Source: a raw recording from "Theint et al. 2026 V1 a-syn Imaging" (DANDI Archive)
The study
The authors inject primary visual cortex (V1) of Thy1-jRGECO1a mice with alpha-synuclein pre-formed fibrils, which seed aggregates like those of Lewy body dementias, or with a control solution. They image the awake mice through a cranial window over the following months, with and without visual stimuli.

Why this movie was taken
It is one of many recordings made to compare neuronal activity between treatments and over time; nobody chose it for what it shows. Mouse 901, awake and head-fixed, faces a black screen 5 months after injection; no gratings are shown. The file does not say whether it got fibrils or control. Two-photon imaging, upper layers of V1, depth not given. Left: jRGECO1a fluorescence, brighter when neurons and their processes fire; it does not report aggregates. Right: the same field as rise above each pixel's 30th percentile in this clip (black 0%, white +69%); faint flickering grain is photon noise. The clip is 0 to 59.6 s of a longer recording, 150 frames, each averaging 4 raw frames (0.4 s), so fast events are blurred. Pixels 1.1 µm. Frames are aligned sideways; motion in depth and bleaching are not corrected. The picture may be rotated or mirrored.

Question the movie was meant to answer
How much spontaneous activity is there in this field, where, and when?

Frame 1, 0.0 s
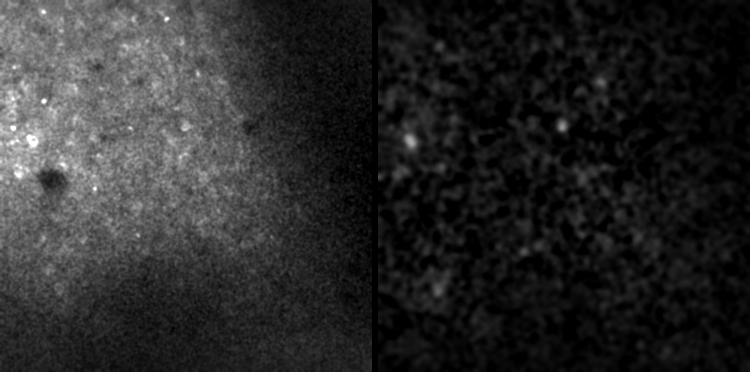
The tissue is upper-layer V1 of an awake mouse, where excitatory neurons exchange spikes through a dense mesh of dendrites and axons. The Thy1 promoter drives jRGECO1a mainly in pyramidal neurons. Spikes open voltage-gated calcium channels, calcium binds the sensor, and fluorescence jumps, then decays over roughly a second or less as calcium is pumped out. With a black screen and no gratings, firing should come mostly from recurrent circuits and the animal's internal state, such as arousal or movement. The wider study asks whether seeded alpha-synuclein changes such activity; this clip, treatment unknown, can only show its level and pattern here.

At the start the network is mostly quiet. Two cells are modestly above their own baselines: one of the bright, ring-like somata near the left edge, its dim centre fitting a nucleus that excludes the sensor, and a smaller soma-like body deeper in the field. A fainter patch near the lower left could be weak activity. The surrounding neuropil shows no shared rise. Small, intense dots without a matching rise may be sensor trapped in lysosomes, known for jRGECO1a, or lipofuscin. The dark round gap is probably a blood vessel. Signal is poor in the shaded margins, so silence there says little.

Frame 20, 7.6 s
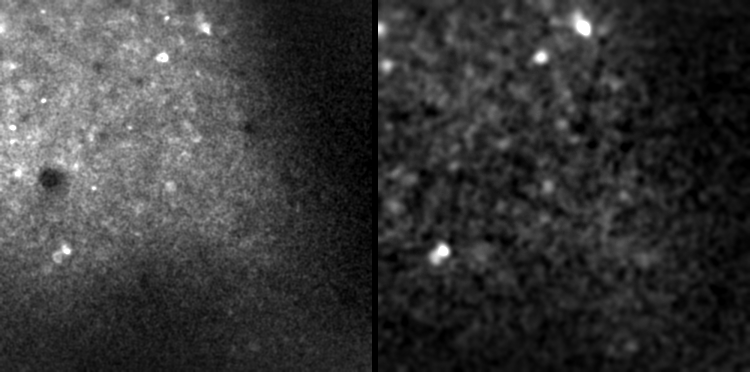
The network fires in brief, sparse bursts separated by near-silence. At 0.4 s at least four somata are bright while the neuropil rises by about 6%, and around 2.4 s at least four scattered somata rise together, then fade by 4.0 s. Short spike bursts followed by calcium clearance would fit, since fluorescence in Thy1-jRGECO1a neurons of V1 halves in under 0.2 s (PMC6181368). The ring-like soma near the left edge stays elevated in most samples and peaks at 4.4 s, probably through repeated firing, then nears baseline by 5.6 s. Another cell joins the 2.4 s event, rises alone at 5.2 s and returns brighter at 7.6 s, so some neurons are recruited repeatedly.

The strongest event starts at 7.2 s, when one cell near the top edge and two touching cells below the vessel rise steeply; more join by 7.6 s. The neuropil climbs about 9% with them, suggesting shared input to many dendrites and axons. An arousal or movement signal could supply it, but behaviour is not shown. The ring-like soma is only a faint outline in the raw view and the vessel's profile narrows from 7.2 s, so a small depth shift may partly decide which cells are seen.

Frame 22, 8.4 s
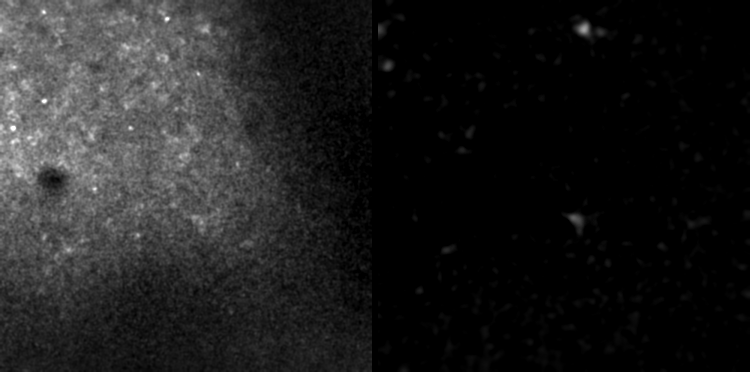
The burst collapses within 0.8 s, and calcium clearance can explain most of it. The two touching somata below the vessel lose nearly half their rise by 8.0 s and almost all by 8.4 s, and the soma beside the strongest cell follows. That speed fits extrusion and buffering after a short burst, because this indicator halves in under 0.2 s in such neurons (PMC6181368). The strongest cell and one near the left edge fade more slowly and stay above baseline, perhaps from larger calcium loads or further spikes.

The neuropil falls by about 15% from 7.6 to 8.4 s, in the lit tissue and, less strongly, in the shaded margins, which are the same tissue seen through shade. Fixed bright dots hold their brightness on average while the tissue around them dims, which neither dimmer illumination nor a general loss of focus would produce. Texture and vessel outline also barely change between 8.0 and 8.4 s. The drop is therefore probably a real quieting of axons and dendrites, supporting shared input to the burst. A new tapered patch in the middle of the field at 8.4 s could be an active pyramidal soma or simply tissue entering focus.

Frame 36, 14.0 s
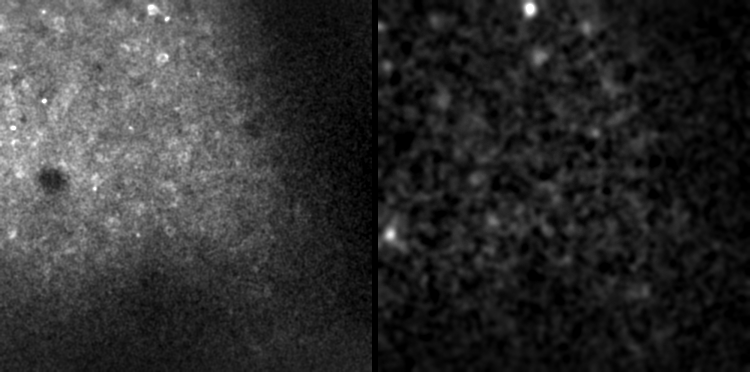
After near-silence from 8.4 to 9.6 s, the network resumes sparse firing with changing membership. The neuropil jumps at 10.0 s as the strongest cell of the 7.6 s burst brightens again. At 10.4 s several separated somata rise, including an elongated body above and beside the vessel. That body falls within 0.4 s but stays weakly above its surroundings and recovers slightly around 12.4 to 13.2 s, consistent with a burst followed by a few further spikes. The strongest cell rises once more at 11.2 s, so it is a repeat participant.

At 13.6 s one soma in the right half of the lit tissue briefly dominates. By 14.0 s two others have taken over, one near the top edge and one at the left edge below the vessel's level; neither stood out at 13.2 s. A ring-shaped soma with a dark nucleus rises modestly too, so recruitment rotates rather than recurring as one fixed group.

The neuropil stays low from 11.6 to 12.8 s and returns by 13.2 s, in step with the somata. This fits shared input that waxes and wanes. The tapered patch fades by 9.2 s, but signal returns at its position at 10.4 s, so a real active cell is somewhat more likely.

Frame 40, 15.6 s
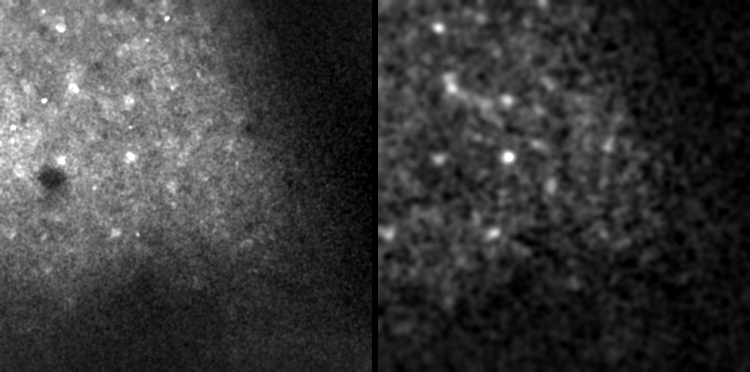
The network passes from near-silence to one of its broader co-active events in this clip. The top-edge soma and the left-edge soma fade by 14.4 s and are weak by 14.8 s, when a soma right of centre and an elongated body near the top edge rise briefly instead. At 15.6 s at least six separated bodies brighten together, none of them strong 0.4 s earlier. They include a soma on the vessel's upper rim, a different cell from the elongated 10.4 s participant about 50 µm away, and the left-edge soma returning modestly. One cell lights up with a process trailing from it, which suggests calcium entering a dendrite as well as its soma, though a neighbouring fibre could be overlapping.

The neuropil rises by about 8% at 15.2 s and by about 13% at 15.6 s, relative to 14.8 s, so the diffuse rise leads the somata by one sample. Widespread synaptic input that then recruits a few cells to spike would fit, perhaps linked to arousal. However, the tissue texture shifts and the vessel's profile widens between 15.2 and 15.6 s, so a small depth shift may be exaggerating both the number of cells and their synchrony.

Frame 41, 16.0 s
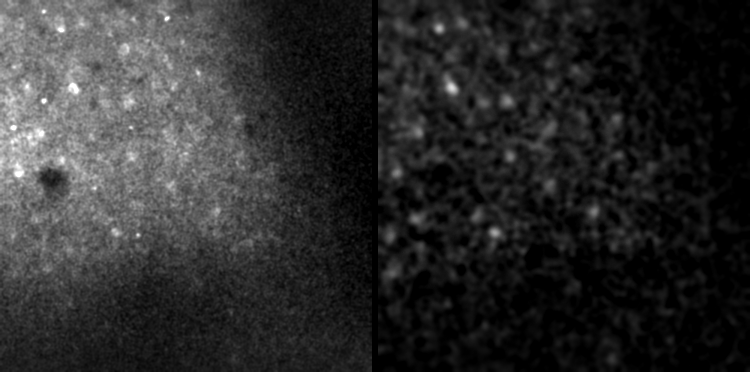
The 15.6 s event subsides within 0.4 s, leaving a few neurons with residual calcium. The brightest soma loses well over half its rise and the soma on the vessel's upper rim nearly vanishes, while the cell with the trailing process and one below the middle of the field stay elevated. Those two may have fired more spikes, or later ones.

The trailing process loses its continuous signal before its soma does. Thin dendrites generally clear calcium faster because they have more membrane per volume, but a fibre leaving focus would look the same.

The neuropil also falls by about 7%, a speed the indicator's fast decay allows (halving in under 0.2 s in V1 of this type of mouse, PMC6181368). The tissue texture does not return to its state before 15.6 s, so the plane did not simply shift back, and calcium clearance probably explains most of the collapse. Several weak soma-sized rises appear, including one toward the lower right of the lit tissue. They could be late spikes or rises that the brighter neuropil had masked.

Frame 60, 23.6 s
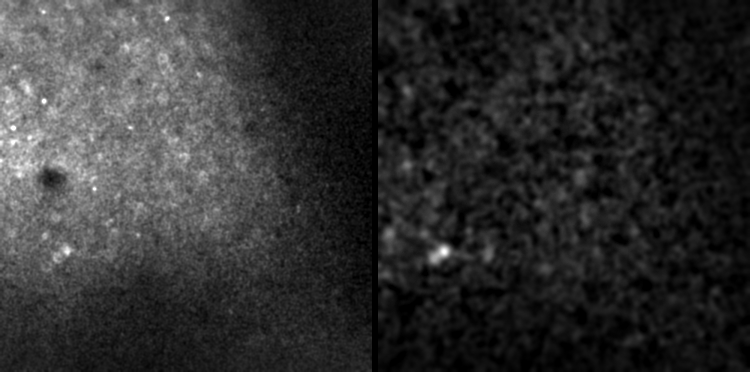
The network keeps passing activity between small groups, some of them probable repeats. From 16.4 to 17.6 s about five to nine scattered cells are up in each sample, and the cell that had a trailing process at 15.6 s stays bright through 18.0 s. Two seconds far exceeds the indicator's decay, so it probably spiked repeatedly. By 18.4 s that group has gone, replaced by two touching somata below the vessel and a strong soma near the top edge. All three positions match the cells that led the 7.6 s event, so the same trio probably fires again. Shared input could drive it, although light spilling between the touching neighbours could inflate their own synchrony.

At 21.2 s a soma against the vessel dominates, with a fainter elongated body nearby; both are gone by 22.4 s. The pair returns at 23.6 s without the top-edge cell, so the trio is not obligatory.

Between 19.2 and 20.0 s the field is nearly silent and the neuropil drops with it. Fixed bright dots do not dim, so this is probably a true lull. From 18.4 s the vessel's profile narrows again, so a small depth shift may partly decide which cells are visible.

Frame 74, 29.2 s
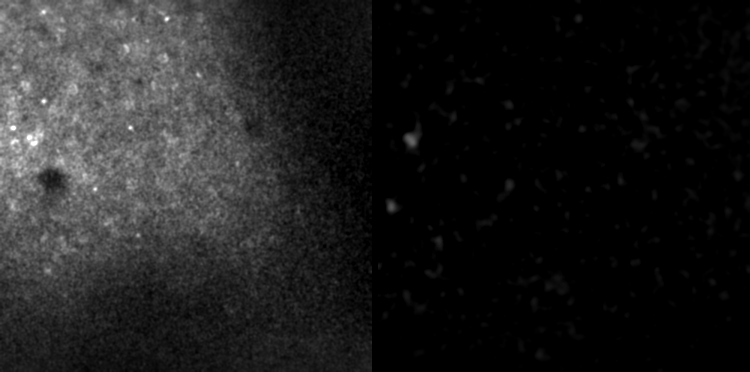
The network is busier for several seconds, then alternates bursts with near-silence. At 24.0 s the neuropil peaks at about 12% above baseline while a soma near the top, a left-edge soma and several weaker cells rise together and the touching pair fades. The ring-shaped cell near the top follows at 24.4 s, and a soma below the vessel flares at 25.2 s, so this event is drawn out rather than a single volley. By 26.0 s little stands out.

At 26.4 s three separated somata rise. The middle one is strongest at 26.8 to 27.2 s, when a cell just beside it also brightens. Both are near baseline by 28.0 s and rise again at 28.4 s, consistent with two spike bursts. The signal bridging them could be a process or light spilling over. Near the other two, different spots are brighter at 27.2 s, and one original cell returns by 28.4 s.

Neuropil and somata fall together at 27.6 to 28.0 s, rise together at 28.4 s and fall again by 29.2 s, as expected if shared input comes and goes. At 29.2 s a ring-like soma above the vessel, next to a second active cell since 28.4 s, and a left-edge body keep residual calcium.

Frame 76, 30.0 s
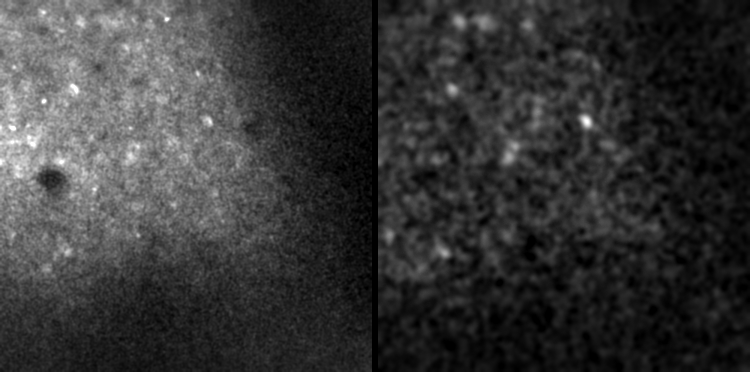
The network goes from near-silence to a scattered co-active event within one 0.4 s sample. At 29.6 s no soma clearly stands out. By 30.0 s a soma near the right edge of the lit tissue, in the position of a 26.4 s participant, rises most steeply, joined by a crescent-shaped cell above the vessel's level, two adjoining bodies mid-field, and weaker ones near the top edge and at lower left. Such sharp, local rises fit calcium entry during short spike bursts, perhaps triggered by common recurrent or arousal-related input.

The neuropil climbs by about 18% of baseline in the same step, one of its largest swings so far. It also brightens in the shaded margins, as expected if they are the same tissue seen through shade, so widespread recruitment of axons and dendrites is the likelier reading. Tissue texture changes a little as well, so a small depth shift may add some cells. The ring-like soma above the vessel that was bright from 28.4 to 29.2 s loses its signal at 29.6 s while the fixed dot beside it stays bright, so its earlier rise was probably firing.

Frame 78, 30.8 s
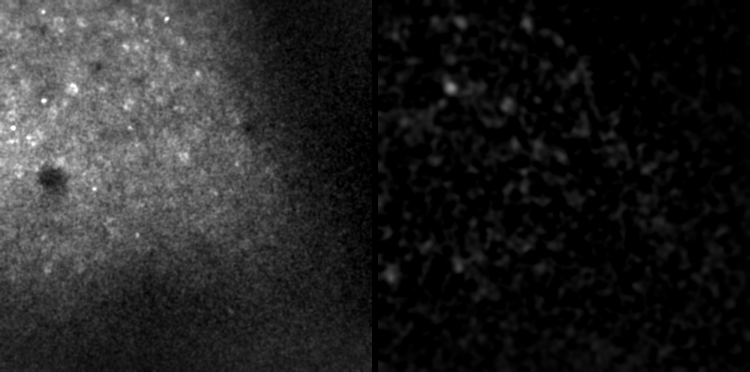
The co-active event changes hands and then collapses, so it is better read as a short sequence than as one synchronous volley. By 30.4 s the right-edge soma has lost much of its rise and only one of the two adjoining mid-field bodies remains. Meanwhile the crescent-shaped cell above the vessel brightens, a compact neighbour appears beside it, and a bridged pair of bodies rises between that cell and the right-edge soma. Its position matches the bridged pair of 27.2 s, so these cells were probably recruited again. Staggered spike bursts with rapid calcium clearance would fit.

By 30.8 s only the crescent-shaped cell stands out, with one of the bridged pair weakly above baseline, probably from more or later spikes. The crescent now looks like a ring around a dark nucleus, supporting a real neuron.

The neuropil falls by about 8% between 30.4 and 30.8 s, along with the somata. Tissue texture and vessel outline hardly change and fixed bright dots do not dim, so the collapse is probably a real end to shared input followed by fast calcium clearance, rather than movement in depth.

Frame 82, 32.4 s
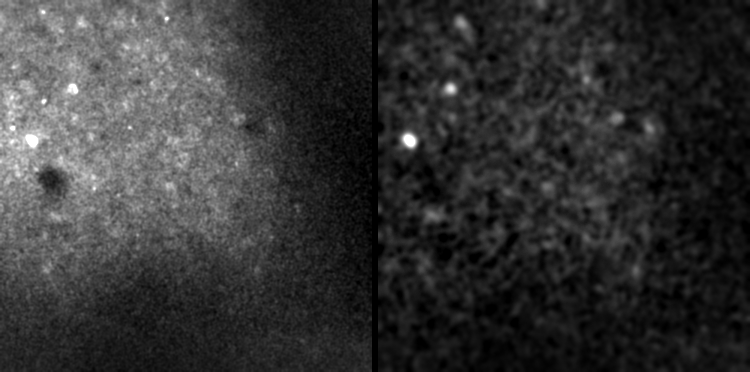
One neuron just above the vessel fires what is probably a strong spike burst, while few others join. It is absent at 31.6 s, when the neuropil also dips, then appears at 32.0 s as a ring around a dark nucleus. By 32.4 s it reaches the top of the scale. A two-step climb within 0.8 s suggests spikes adding calcium faster than it is cleared. Its filled-in centre probably reflects blur from very bright cytoplasm. The position matches the ring-like soma active in the first seconds and again at 28.4 to 29.2 s, so this is a repeat participant.

The crescent-shaped cell stays elevated at 31.2 s, dims strongly by 31.6 s and climbs again at 32.4 s, fitting renewed firing. A top-edge body is already up at 32.0 s, so the group is staggered. Weak rises beside a dark gap near the right margin coincide with that gap changing shape, so they may be movement.

The neuropil recovers from 31.6 to 32.4 s as these cells rise, but few somata take part, so widespread input need not make many neurons spike.

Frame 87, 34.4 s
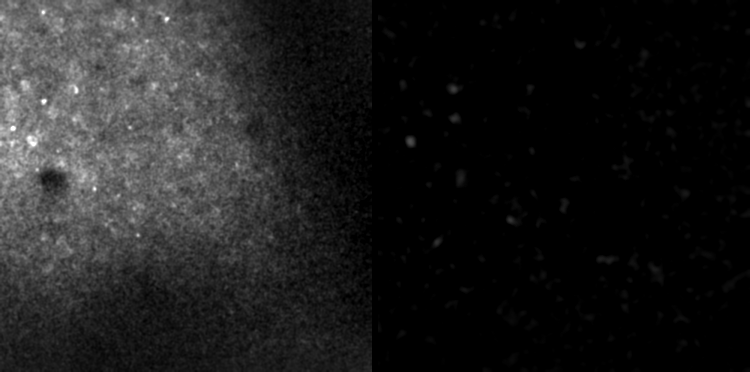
Two neurons above the vessel carry most of the activity for about 2 s, while other cells join only briefly. The strong soma stays near the top of the scale at 32.4, 32.8, 33.6 and 34.0 s, and the crescent-shaped cell stays elevated through 34.0 s. This outlasts one short burst, so repeated spiking is probable.

The strong soma loses more than half its rise at 33.2 s and regains it by 33.6 s. A pause between bursts could do this, because the indicator halves in under 0.2 s (PMC6181368), but a brief movement remains possible: several other somata appear at the same moment, two of them gone by 33.6 s. A faint strand between the two main cells could be a dendrite or axon crossing the plane, but does not show that the cells are connected. A mid-field soma and another below the vessel last through 33.6 s, then fade as a cell just below the crescent-shaped one lights up at 34.0 s.

By 34.4 s only faint rises remain and the neuropil has fallen by about 8%. Fixed bright dots keep their brightness, so most of this collapse is probably real: firing stops and calcium is cleared. A slight change in texture leaves some room for a depth shift.

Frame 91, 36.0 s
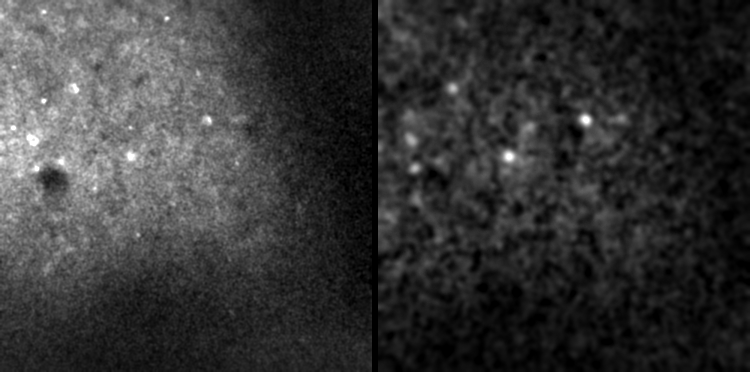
The network drops to near-silence, then restarts in stages and ends with two neurons probably firing strong spike bursts. At 34.8 s almost nothing is above baseline; the soma above the vessel is faint in the raw view while the fixed dot beside it stays bright, so its calcium has probably been cleared. It returns faintly at 35.2 s, brightens at 35.6 s and stands out less by 36.0 s, consistent with a brief new burst. Two weaker mid-field rises at 35.2 s mostly fade by 36.0 s.

Within the last 0.4 s, one soma mid-field and another near the right edge of the lit tissue rise steeply. Both positions match participants in the 30.0 s event, so this looks like renewed recruitment of the same cells. The crescent-shaped cell returns and a small body at the vessel's rim brightens.

The neuropil recovers in two steps, at 35.2 s and again at 36.0 s, when it stands about 17% higher than at 34.8 s. Because it climbs with the somata and more strongly in the lit tissue than in the shaded margins, widespread synaptic input is a plausible driver of the restart.

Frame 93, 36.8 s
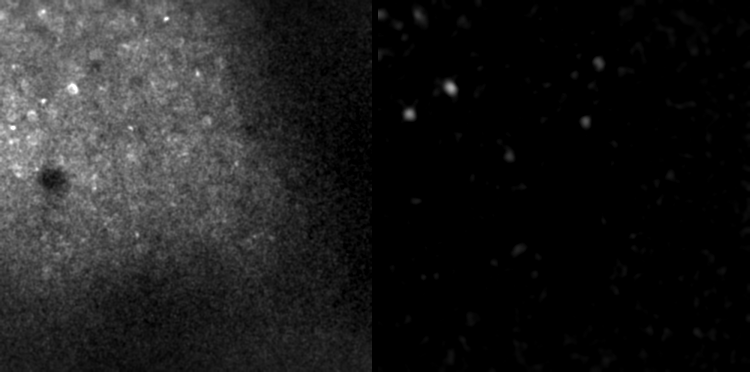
Activity passes from the first two neurons to another pair. The mid-field soma and the one near the right edge of the lit tissue stay strong through 36.4 s, so their bursts probably lasted beyond one sample. The crescent-shaped cell climbs steeply at 36.4 s, and a ring-like soma between it and the earlier strong cell above the vessel also lights up. By 36.8 s this later pair keeps more signal than the first, although all four have dimmed. That ranking fits later or additional spikes in the new pair, while calcium is already being cleared from the first.

The neuropil falls by about 11% between 36.4 and 36.8 s, in the shaded margins as well as the lit tissue. Texture and vessel outline hardly change and fixed bright dots do not dim, so most axons and dendrites have probably gone quiet. The two late neurons therefore keep firing, or hold their calcium, while the surrounding input lapses. The strong cell above the vessel has also returned to baseline, most simply because it stopped spiking. A weak new rise near the upper right edge of the lit tissue could be brief firing.

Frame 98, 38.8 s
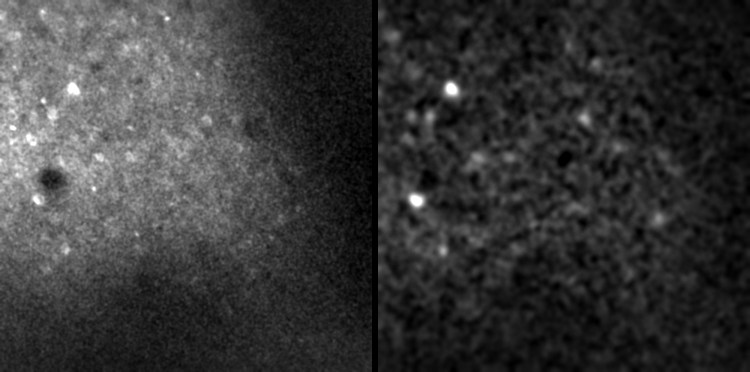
Activity now centres on two neurons that probably fire repeated bursts, the crescent-shaped cell above the vessel and a soma on the vessel's lower rim. The crescent-shaped cell never returns to baseline: it holds at 37.2 s, peaks at 37.6 s, declines through 38.4 s and reaches the top of the scale at 38.8 s. Since its calcium would otherwise be cleared within a second or so, renewed spiking best explains this. The rim soma appears at 37.6 s, loses about half its rise by 38.0 s, then triples to about 80% above baseline between 38.4 and 38.8 s. Rising together twice could reflect common input, but two coincidences are weak evidence.

The ring-like soma recovers at 37.6 to 38.0 s and then fades, and a cell between it and the top edge is active mainly from 37.6 to 38.4 s.

From 36.8 to 38.4 s the two main cells are active over a quiet neuropil. The neuropil then rises by about 11% at 38.8 s and weaker somata brighten mid-field and below the vessel, so broader input probably joins in. The two dominant cells far exceed it.

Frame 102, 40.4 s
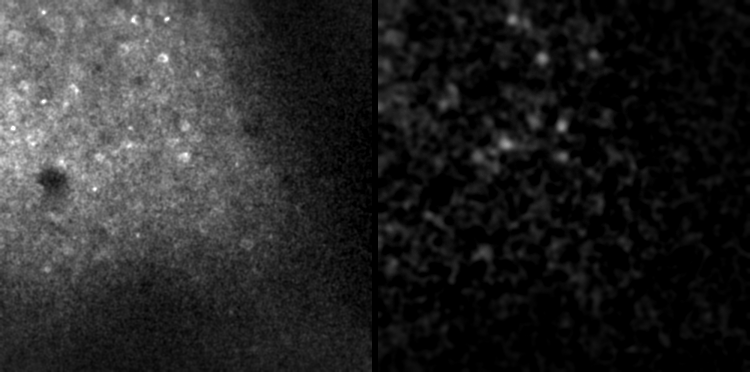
Activity spreads from the two dominant neurons to a mid-field group in one of the broadest stretches of the clip so far, with about ten somata up between 39.2 and 40.0 s. The rim soma loses nearly half its rise by 39.2 s and most of it by 39.6 s, a decline slower than the indicator alone, so a few further spikes are likely. The crescent-shaped cell stays near the top of the scale through 39.6 s, so it probably kept spiking, then falls steeply. A soma near the left edge, well above the vessel, flares at 39.2 s and fades within 0.8 s, while one of the touching pair below the vessel stays up from 38.8 to 40.0 s.

Mid-field, at least two somata are already up at 39.2 s, an elongated body joins at 39.6 s, and at 40.0 s it peaks, with three neighbouring somata also bright. They brighten while the neuropil is already declining, so they do not simply mirror shared input; local excitation could carry them on.

All four weaken by 40.4 s as the neuropil falls further. A ring-shaped soma near the top edge rises instead, probably a new burst, though slight texture change at 40.0 s means focus may contribute.

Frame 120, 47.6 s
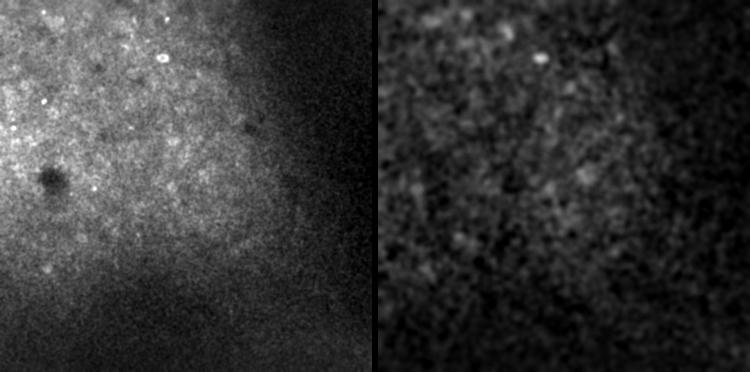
One neuron dominates an otherwise quiet stretch: the ring-shaped soma near the top edge, which fires three separate bursts. It rises by about 50% at 40.8 s together with a neighbour nearer the edge. After near-silence from 41.6 to 43.2 s it jumps from baseline to the top of the scale at 44.4 s, stays there at 44.8 s and is back near baseline by 45.6 s. It rises again at 46.8 s and holds at 47.2 and 47.6 s. Because its strongest rise comes while the neuropil is low, it does not depend on widespread activity and may reflect input private to this cell or its own excitability. A mid-field cell rises modestly at 44.4 to 45.2 s and again at 46.8 s, and a ring-like soma above the vessel is weakly up at 44.0 s.

The long lulls, including the deepest drop at 46.0 s, are shared by somata and neuropil while fixed bright dots do not dim. They are probably true network silences rather than lost signal.

By 47.6 s the neuropil stands about 20% above its 46.0 s level, yet few somata rise with it. Widespread synaptic input that stays mostly below spike threshold would fit.

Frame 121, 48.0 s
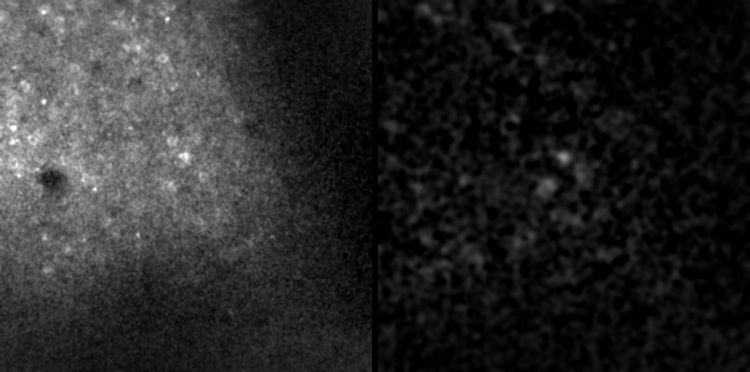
Activity passes from the ring-shaped soma near the top edge to a small mid-field cluster. The ring soma loses nearly all its rise within 0.4 s, yet its outline and dark nucleus remain visible in the raw view. Losing focus is therefore not the whole explanation, and calcium clearance after a short spike burst becomes more likely, with the broad signal drop exaggerating its speed.

Mid-field, one compact soma newly brightens, standing out in the raw view too, while the body just below it, faint at 47.6 s, becomes clearer. Because they gain while their surroundings dim, new spikes are plausible in both. A third neighbour, already up at 47.6 s, is weakening, so the cluster is staggered.

The diffuse rise at 47.6 s has largely gone, mostly in the lit tissue. Brief neuropil input would fit, but many somata also sharpen at once, so a shift in depth probably contributes, and could favour the new soma.

